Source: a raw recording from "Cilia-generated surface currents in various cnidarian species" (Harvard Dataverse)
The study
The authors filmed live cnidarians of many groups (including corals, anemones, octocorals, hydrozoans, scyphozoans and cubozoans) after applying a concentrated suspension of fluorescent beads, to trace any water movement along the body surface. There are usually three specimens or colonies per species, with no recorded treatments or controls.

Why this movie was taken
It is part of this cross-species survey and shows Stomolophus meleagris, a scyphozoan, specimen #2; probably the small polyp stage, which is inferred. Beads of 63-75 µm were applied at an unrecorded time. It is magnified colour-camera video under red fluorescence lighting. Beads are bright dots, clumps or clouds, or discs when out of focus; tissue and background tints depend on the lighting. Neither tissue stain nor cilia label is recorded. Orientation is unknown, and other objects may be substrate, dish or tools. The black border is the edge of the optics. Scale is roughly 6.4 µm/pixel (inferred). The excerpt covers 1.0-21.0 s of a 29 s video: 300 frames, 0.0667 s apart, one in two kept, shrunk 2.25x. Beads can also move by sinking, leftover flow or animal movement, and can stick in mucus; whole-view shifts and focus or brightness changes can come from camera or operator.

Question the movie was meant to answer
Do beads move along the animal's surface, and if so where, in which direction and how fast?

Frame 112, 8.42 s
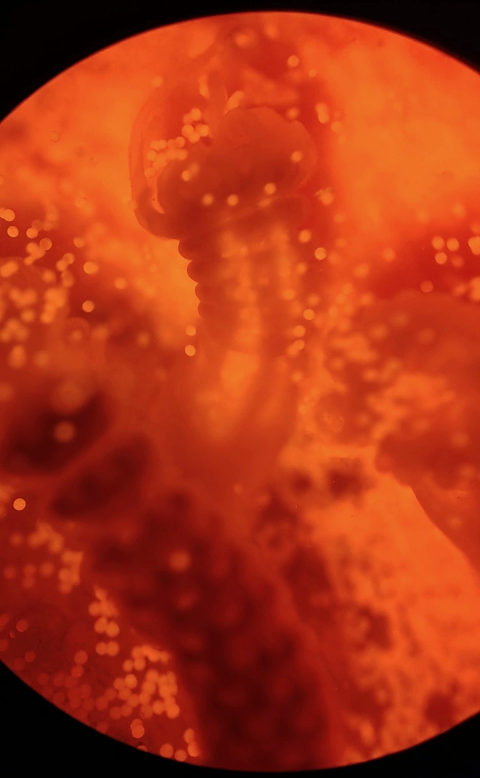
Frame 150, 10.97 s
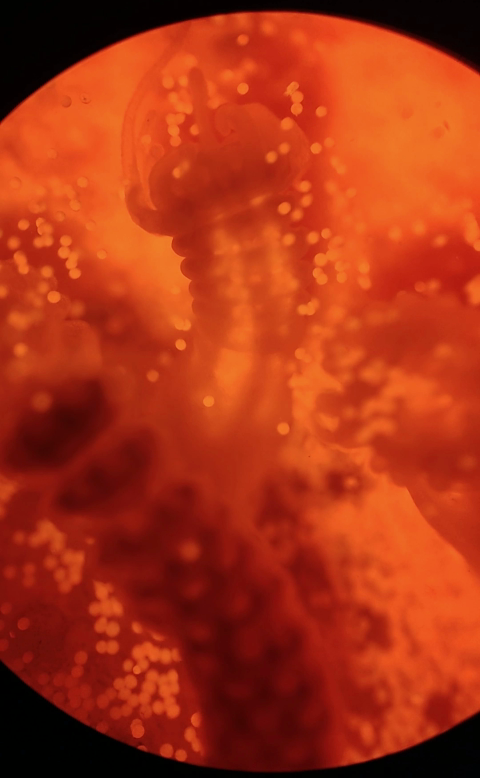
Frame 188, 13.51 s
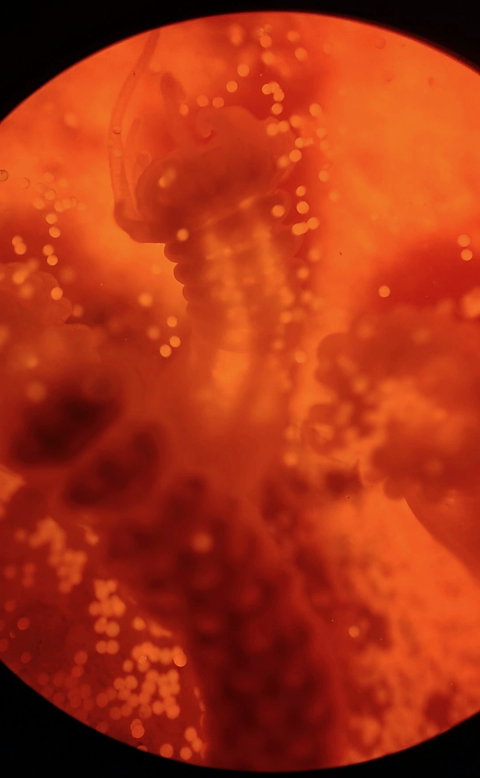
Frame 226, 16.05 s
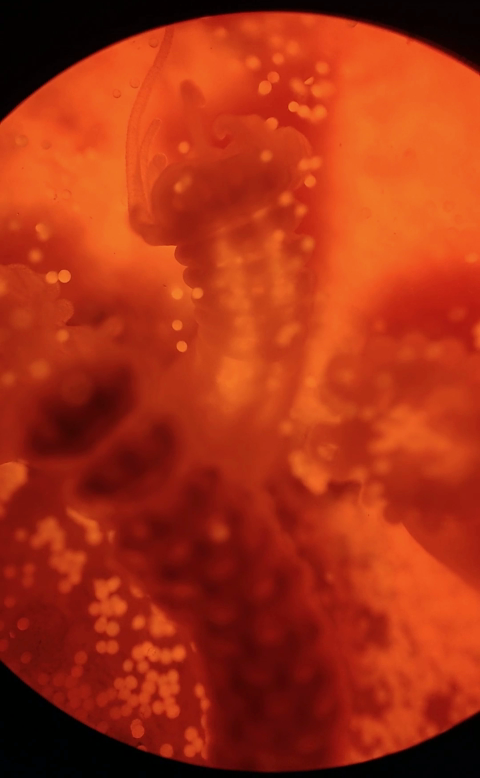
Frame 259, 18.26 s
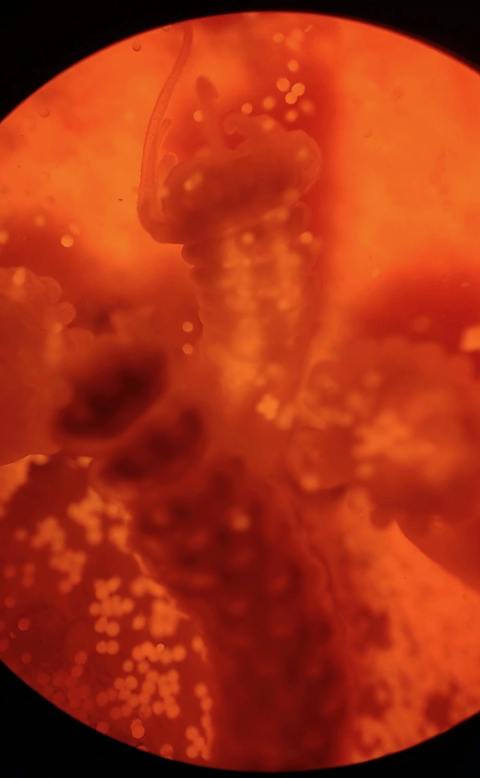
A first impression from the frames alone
Evenly spaced bulges and a lattice of cross-lines suggest an early strobila with more furrows than expected. Frames: small regular bulges line the flank from about 6 s. By 14-19 s the lengthwise bright bands on the face are broken by transverse lines into rows of bright patches. The bulges survive the bend at 8.1-8.4 s. Established knowledge: furrows in scyphozoan polyps mark strobilation, and the notes cite one to three ephyrae for this species. Inference: several furrows crossing the gastric septa would give such a lattice. The number seems high, so contraction wrinkles or an unusually polydisc strobila both deserve checking. Some of the change in visibility may come from focus.

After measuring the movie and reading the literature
Jellyfish polyp appears to be dividing into discs
One filmed cannonball-jellyfish polyp carries three to four rounded rings below its crown that are most likely the start of its division into young jellyfish, but the film cannot show how many young jellyfish will actually form.

The decisive tests are missing: nobody followed this polyp to release of young jellyfish, relaxed its muscles or stained it. What follows is a reading of shape in one animal in one movie.

The shape is real. Below the crown, the left flank carries three rounded bulges bounded by notches and a fourth with a weak lower edge. The right flank carries three larger lobes. Both are plain in single raw frames, so averaging did not make them. Traced frame by frame, the left notches sit about 23 and 18 px apart in 167 of 176 frames. That detector is loose: decoy lines passed it in 91 and 133 of 176 frames. The flank differs in repeatability: its profile correlates at 0.86 between distant frames, against 0.54 and 0.25 for the decoys. On the face, bands stay within 2.5 px in three windows, and by eye the upper two cross-lines run towards notches on both flanks. The bulges are already present at frames 15-45. They were hidden by beads, and did not arise at 6 s as the first reader's timing might suggest.

An early strobila is the best explanation, about 85%. The furrows are strongest under the crown and fade downward, as strobilation does (established knowledge). Neighbours carry rings of lobes that look like lappets, an inference. The source authors state that they recorded two strobilae of this species; whether specimen #2 is one is not said.

Some evidence points the other way. Specimen #1 has shallow notches on one flank, and none of the other three movies shows the full pattern in its focal animal. The pitches of the two flanks differ. The stalk landmark distance falls 6.5%, which could be tilt or contraction. One template-matched flank distance fell from 44.0 to 37.9 px, although direct tracing stays at 40.5-42 px. Control flanks could not be traced automatically.

The number is less certain than the process. Counting the crown as one disc, three bounded rings would make four, and faint lower bands would make five or six. Published tables give one to three ephyrae (PMC8445090, PMC6104977). But the right flank shows only three lobes, and the lower left bulges could be wrinkles, so a normal count is not excluded. Relatives make up to 17, so even a high count would be a new case of a known process. A 2021 study of Stomolophus sp. 2 could not be read. Keeping such an animal, relaxing it, and counting rings and released ephyrae would settle it.

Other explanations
1) Contraction wrinkles in a plain polyp, about 13%. For: specimen #1 has one-sided shallow notches; the distance from crown to a lower landmark falls 6.5%, and one template-matched flank distance fell from 44.0 to 37.9 px. Against: lobes on both flanks, and direct notch tracing gives a near-constant two-interval sum of 40.5-42 px in every block, so the template value is probably patch drift. Specimen #1's spacing could not be measured. 2) Strobila with only the upper furrows real and the lower ones wrinkles, so a normal count of 2-3 ephyrae: about 35-40% overall, supported by the right flank's three lobes and the fading lower bulges. 3) Beads, focus or averaging artefact, under 3%: the bulges are visible in single raw frames. 4) Wrong species label: about 10%, cannot be tested here; other rhizostomes make 5-17.

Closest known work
PMC8445090 (opened, passages) is the nearest for the count: its table lists S. meleagris as 1 (monodisc) or 2-3 (polydisc) ephyrae, and relatives such as Catostylus tagi up to 15 and Rhopilema esculentum 7-17. PMC6104977 (opened, passages) lists S. meleagris 1-3, typically 2, citing Calder 1982 (original not available). PMC13111671 (opened, passages): source paper; same species, strobilae recorded, no disc count in the passages read. PMC4415277 (opened, passages): polyp muscle cords persist in Chrysaora strobilae. PMC8300628 (opened, passages): its abstract gives monodisc strobilation in Acromitus. Left as new: only a possible higher number of rings in one animal. Gomez-Salinas et al. 2021 on Stomolophus sp. 2, cited in PMC8445090, was not readable and may already report more.

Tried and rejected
My first per-frame criterion (a notch triplet) passed in 52-78% of decoy frames, so I replaced it with profile repeatability. Median-edge tracing failed in frames 286-300 and was noisy in 266-284. Automatic tracing of control polyps failed because settled beads mimic the edge; specimen #1's trace failed too, so controls are visual only. Template tracking of the flank gave 44.0 to 37.9 px and then drifted to 4.5 px after frame 240. Two searches for the Stomolophus sp. 2 paper found nothing readable.

